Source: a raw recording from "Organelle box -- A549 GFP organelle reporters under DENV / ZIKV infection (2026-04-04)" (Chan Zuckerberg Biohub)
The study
Live human lung adenocarcinoma A549 cells, each well carrying one GFP-tagged organelle marker, were imaged in 3D every 6 h on a spinning-disk confocal, uninfected or with Dengue or Zika virus. The collection allows organelles to be compared across conditions; this field was not chosen for what it shows.

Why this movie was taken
It is one of 18 Zika fields (wells B3, B6) with this marker, from well B6; there are also 18 Dengue and 18 uninfected fields. Left: GFP-tagged GOLGA2, a Golgi apparatus marker, as a maximum projection that may not span the cells' whole depth (gamma 0.7; brightest parts can saturate). Right: label-free phase, one plane, reconstructed from brightfield. Five frames at 0, 6, 12, 18 and 24 h after the first; filming began a few hours after virus was added, exact delay and dose not given. 0.352 µm per pixel. No channel reports which cells are infected. Cells can move, divide or detach unseen between frames. Bleaching, drift and focus are uncorrected; contrast is fixed across the set. Fields of one well may overlap and are not independent replicates.

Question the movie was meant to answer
Do the Golgi marker's distribution and brightness, and the cells' appearance in phase, change over 24 h in a Zika-exposed well, and if so, how does this compare with uninfected and Dengue wells?

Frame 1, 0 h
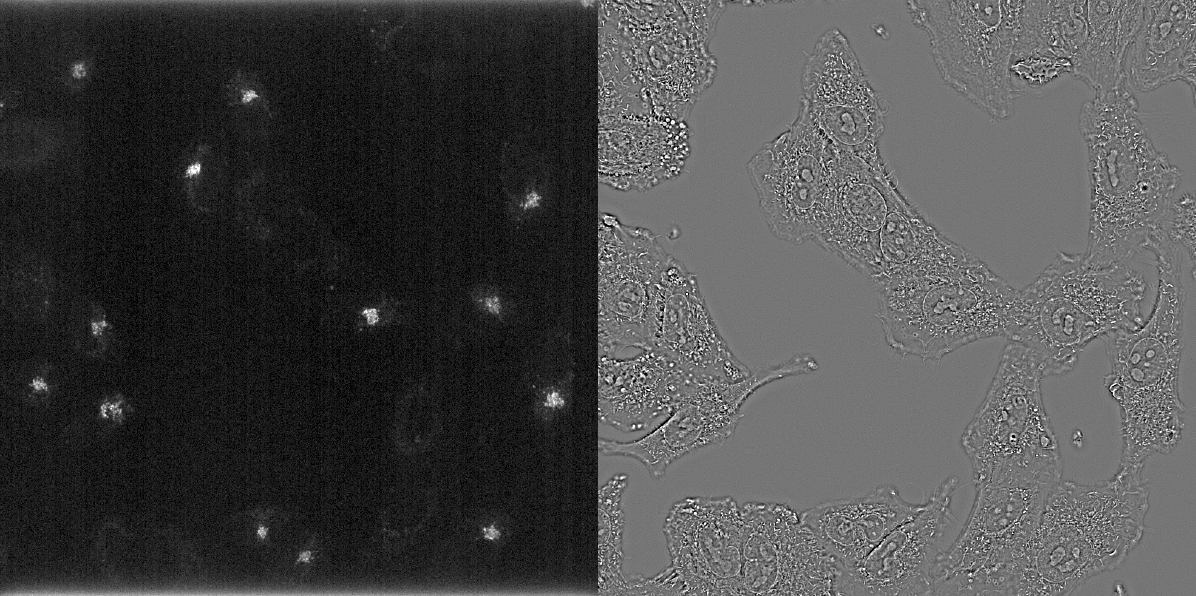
These A549 cells carry GFP-tagged GOLGA2 (GM130), a matrix protein on the cis face of the Golgi, where cargo arrives from the ER. In other work, GOLGA2 helps tether incoming vesicles and, with its partners, link stacks into a ribbon that microtubule motors gather near the centrosome. Zika virus replicates on remodelled ER membranes and buds into the ER lumen. New particles then pass through the Golgi, where their glycans are trimmed and furin matures them. The experiment therefore asks whether infection disperses, compacts or dims an organelle the virus depends on.

At this first time point, the Golgi looks intact. About a dozen cells each hold one compact, lumpy GOLGA2 cluster beside the nucleus, as expected of a centrally gathered ribbon, with only a few specks nearby. Many neighbours show only faint signal around the nucleus or none, probably because they express little tagged protein, so their Golgi cannot be judged.

In phase, most cells are flat, well spread and joined in islands with open space between them, and their nucleoli are distinct. A few cells at the edges are more granular, and one small, dark, shrunken body may be a dying cell. Nothing here identifies infected cells, and virus was already added hours ago, so this is not a true pre-infection baseline.

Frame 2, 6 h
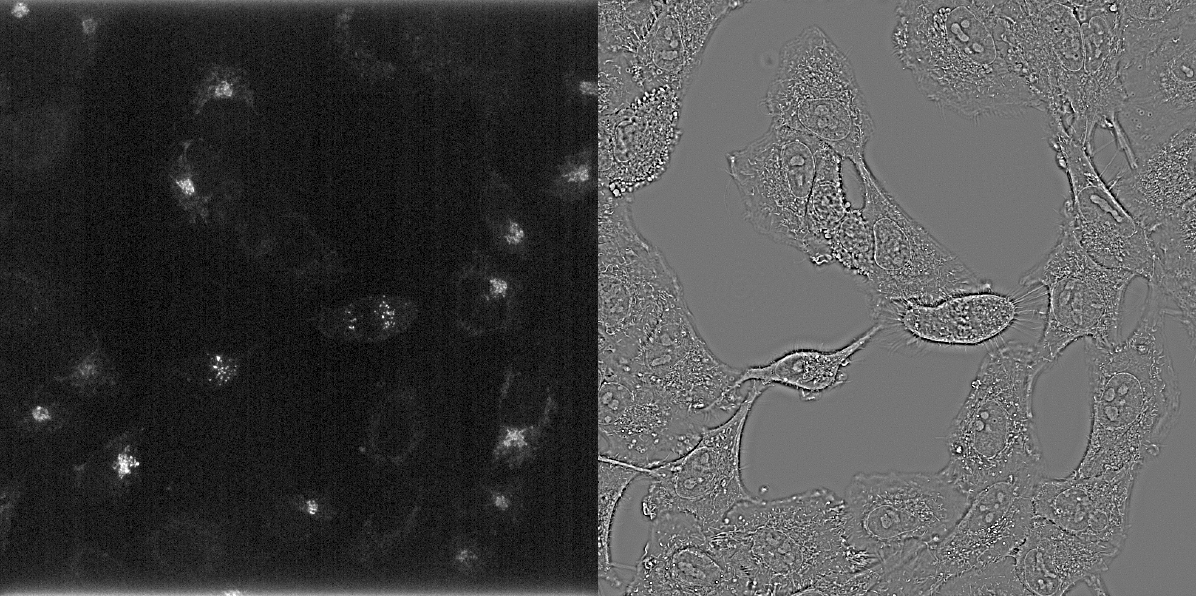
Most cells keep a gathered Golgi ribbon over this interval, but one has broken its Golgi apart, most likely to divide. The cell in the middle of the field, flat with a single compact GOLGA2 cluster at 0 h, has pulled into a thick oval anchored by retraction fibres. Its marker now sits in two groups of separate puncta over a faint cytoplasmic haze. In other cells, CDK1 phosphorylates GOLGA2 at mitotic entry, which blocks vesicle tethering while the ribbon unlinks, so fragments can be shared between daughters. Chromosomes are not labelled, so mitosis is inferred, and stress or viral rounding remains possible.

A second contracted cell, drawn out between two thin tails, holds a looser group of puncta. It could be dividing, migrating or stressed.

Elsewhere, several clusters send faint arms around the nucleus but stay joined, without field-wide dispersal. Cells have shifted and reshaped within their islands, and most remain well spread, so no general infection effect is evident yet.

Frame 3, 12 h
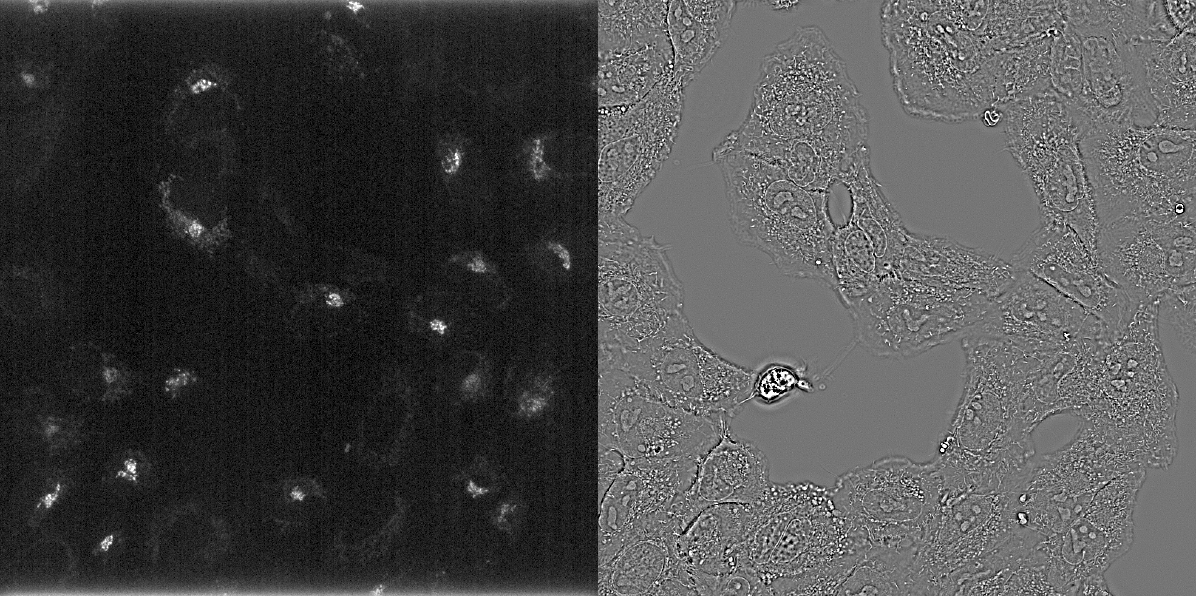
The cell that had broken up its Golgi has probably divided and rebuilt it. Where the thick oval lay, two flat neighbouring cells now each hold one compact GOLGA2 cluster, and the separate puncta and retraction fibres are gone. In other cells, GOLGA2 loses its mitotic phosphorylation at exit, tethering resumes and dynein regathers the fragments near the centrosome. The division itself fell between frames, so incoming neighbours remain possible, but this recovery argues against lasting viral or stress fragmentation.

The second contracted cell took another course. It has shrunk into a small, dense, granular body with a side bleb and a trailing thread, still carrying a clumped, dimmer Golgi signal. This favours death over migration, though neither its cause nor its infection state can be told.

Elsewhere, cells have spread and joined, narrowing gaps in the islands. Most ribbons stay gathered, though some are arced along the nucleus or looser and fainter, so no field-wide Golgi dispersal has appeared by 12 h.

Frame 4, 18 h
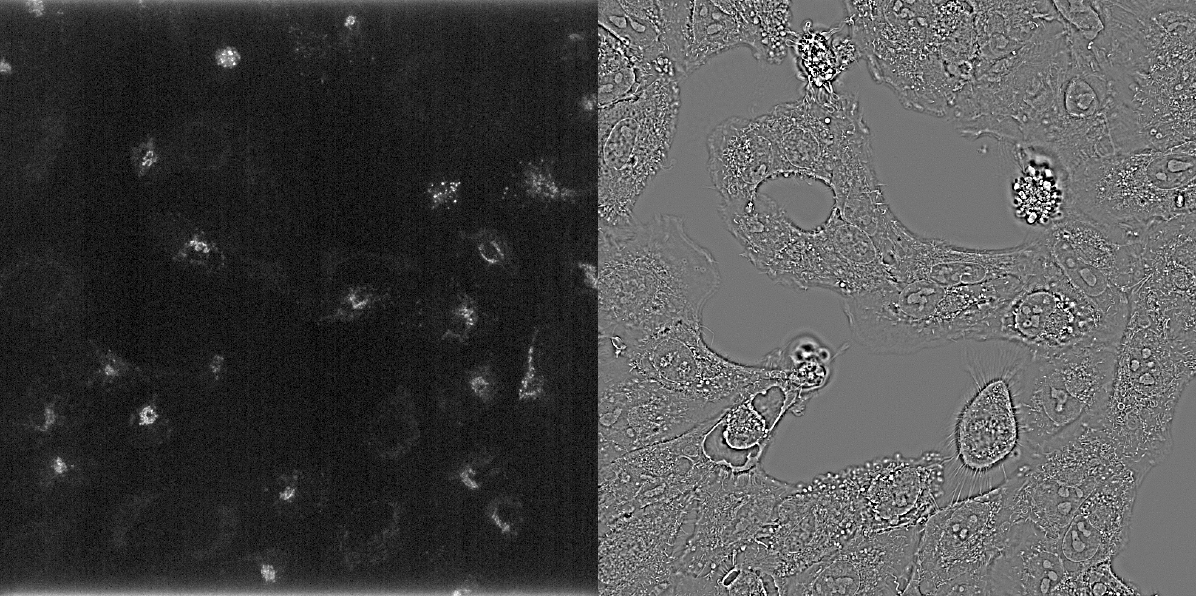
Cell death has become more evident over this interval, and dying cells differ in how their Golgi breaks up. Two new shrunken, blebbed, granular bodies stand at island edges, probably cells that were flat at 12 h. One stands where a flat cell had a curved ribbon at 12 h; its GOLGA2 is now separate puncta of nearly the same total brightness, so the marker was redistributed more than lost. The other holds a compact, lumpy ball. In other cells, apoptotic caspases cut golgins irreversibly [PMC4635215], which would fit the puncta. Collapse of the cell body could explain the ball. The body from 12 h persists with a dimmer clump.

A new kind of change also appears: a contracted, granular cell is flanked by clear, sharply bounded compartments, yet keeps a bright, compact, ring-like Golgi. They could be swollen vacuoles or spaces left as the cell pulled away from its neighbours.

Another cell has rounded into a smooth oval fringed with retraction fibres. It resembles the earlier probable divider, but its faint marker cannot show whether its Golgi dispersed.

Among flat cells, most ribbons stay beside the nucleus. A few are looser, with one spread into puncta and another drawn into a string. Zika could contribute to the deaths or loosening, but infection is unmarked here.

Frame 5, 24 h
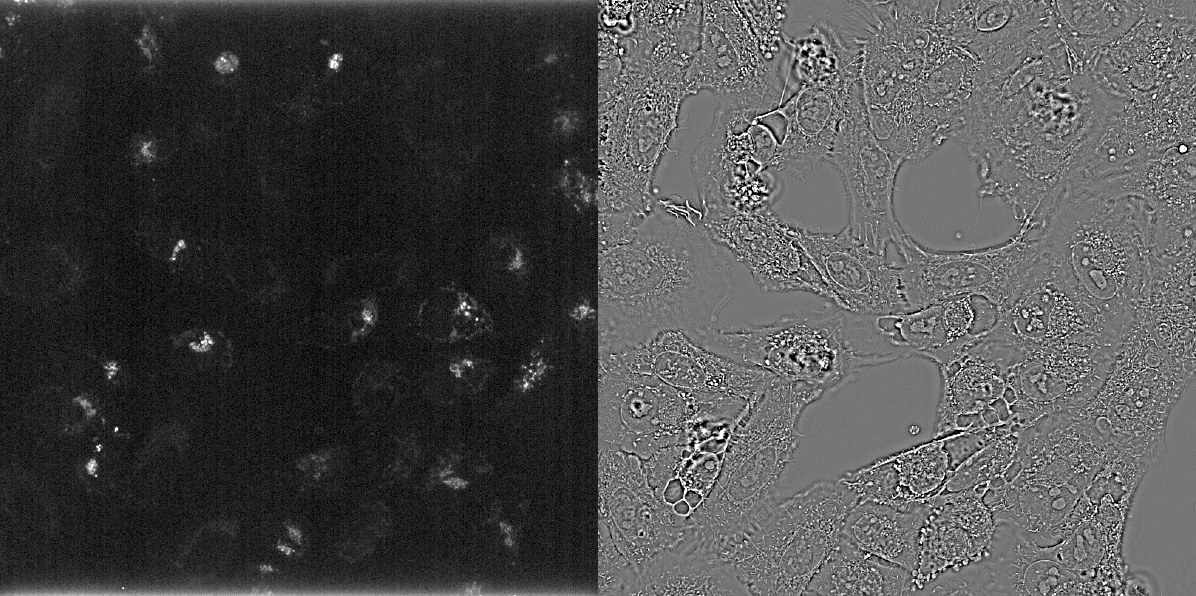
The Golgi loosens further in several flat cells, while granular cells and clear compartments become common. The cell that was most granular and dark-edged on the right at 18 h has flattened, but its GOLGA2 is now bright, coarse clumps scattered beside and around the nucleus. The neighbouring string has become separate puncta, and another flat cell nearby has a similarly broken cluster. By contrast, a cell flanked by clear compartments keeps one compact cluster in granular cytoplasm, so altered appearance and Golgi dispersal do not go together.

Compartments are clearest in a granular cell group on the left, which holds GOLGA2 in a compact mass plus small, bright separate clumps. In other work, Zika can swell the ER into large vacuoles that precede death [PMC6971992]. That could apply here, but stress vacuoles or spaces between retracting cells would look similar.

The upper dying body keeps a dimmer ball of GOLGA2, while the one with bright puncta has left its place. Where the oldest dying body sat, granules now overlie a brighter, compact Golgi, probably another cell's, so they may be debris. In place of the oval cell, two weakly labelled patches now lie in adjacent cells bordered by compartments; it may have divided, or respread beside a neighbour.

Over 24 h, this field shows scattered damage and progressive, uneven Golgi loosening; no channel here ties either to infection.

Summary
GOLGA2 marks the cis-Golgi, the station where cargo, and in infected cells new Zika particles, arrive from the ER. In most labelled cells, the Golgi stays gathered beside the nucleus throughout, as expected if GOLGA2 tethering, stack linking and dynein keep the ribbon together. At 0 h, clusters are compact and cells are mostly flat.

By 6 h, one contracted, retraction-fibred cell has split its marker into two groups of puncta. By 12 h, two flat cells with compact clusters occupy its place, so it probably divided and rebuilt its Golgi. A second contracted cell instead becomes a small blebbed body by 12 h and probably died. Two more shrunken bodies appear by 18 h, one with scattered GOLGA2 and one with a ball, and clear compartments first flank a granular cell. By 24 h, granular cells and compartments are common, and several flat cells have coarse, scattered Golgi clumps. Cells also spread, cutting open space from about 36% to 9% of the field, so growth and damage proceed side by side.

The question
Yes, both change, modestly for the Golgi. In this field, the typical GOLGA2 cluster spreads from about 2.3 to 3.1 µm in radius (intensity-weighted; 4 to 38% growth depending on threshold), and its concentration falls by about a quarter. Two other Zika fields, one from this well and one from B3, also reach about 3.1 to 3.4 µm. A Dengue field changes less in size (2.3 to 2.7 µm), while two uninfected fields tighten (2.4 to 2.2 and 2.9 to 2.4 µm). At 24 h, Zika clusters are broader than uninfected ones at every threshold tried, with no difference at 0 h. Concentration falls by 26 to 42% in the Zika fields and 39% in the Dengue field, against 12 to 20% in the uninfected ones; Zika fields started dimmer, and bleaching and focus are uncorrected. In phase, blebbed granular bodies and clear compartments occur in all three Zika fields and the Dengue field at 24 h, but hardly at all in the two uninfected fields. This supports a virus-associated effect, with limits: few wells, unmarked infection, no pre-virus frame, and more crowded uninfected cells that may have smaller Golgi. The divider shows that dispersal in one cell need not mean viral damage.

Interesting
1. Several clusters form open rings smaller than a nucleus, clearest at 18 h. The ribbon may encircle the centrosome, or a viral replication site: in other work, Zika replication vesicles gather at the centrosome in A549 cells [PMC13288479], and in another cell line a ring-shaped Zika compartment has Golgi at its core and around it [PMC8699624]. The shape is fairly certain, its cause is not. Centrosome and double-stranded RNA or NS3 staining would test this.

2. Dying cells keep GOLGA2 differently: one ball persists from 18 to 24 h, while puncta with nearly the original total signal mark another body at 18 h. Death routes may differ, or only their stage. This rests on two cells, so confidence is low. Frequent imaging with a caspase reporter and inhibitor would help.

3. Cells flanked by clear compartments can keep a compact Golgi at 18 and 24 h, while flat cells without them disperse theirs. ER swelling and Golgi loosening could be separate responses, but the compartments could be spaces between retracting cells. The decoupling is moderately secure, the compartments' identity is not. ER and membrane markers, an extracellular dye and infection staining would distinguish these.

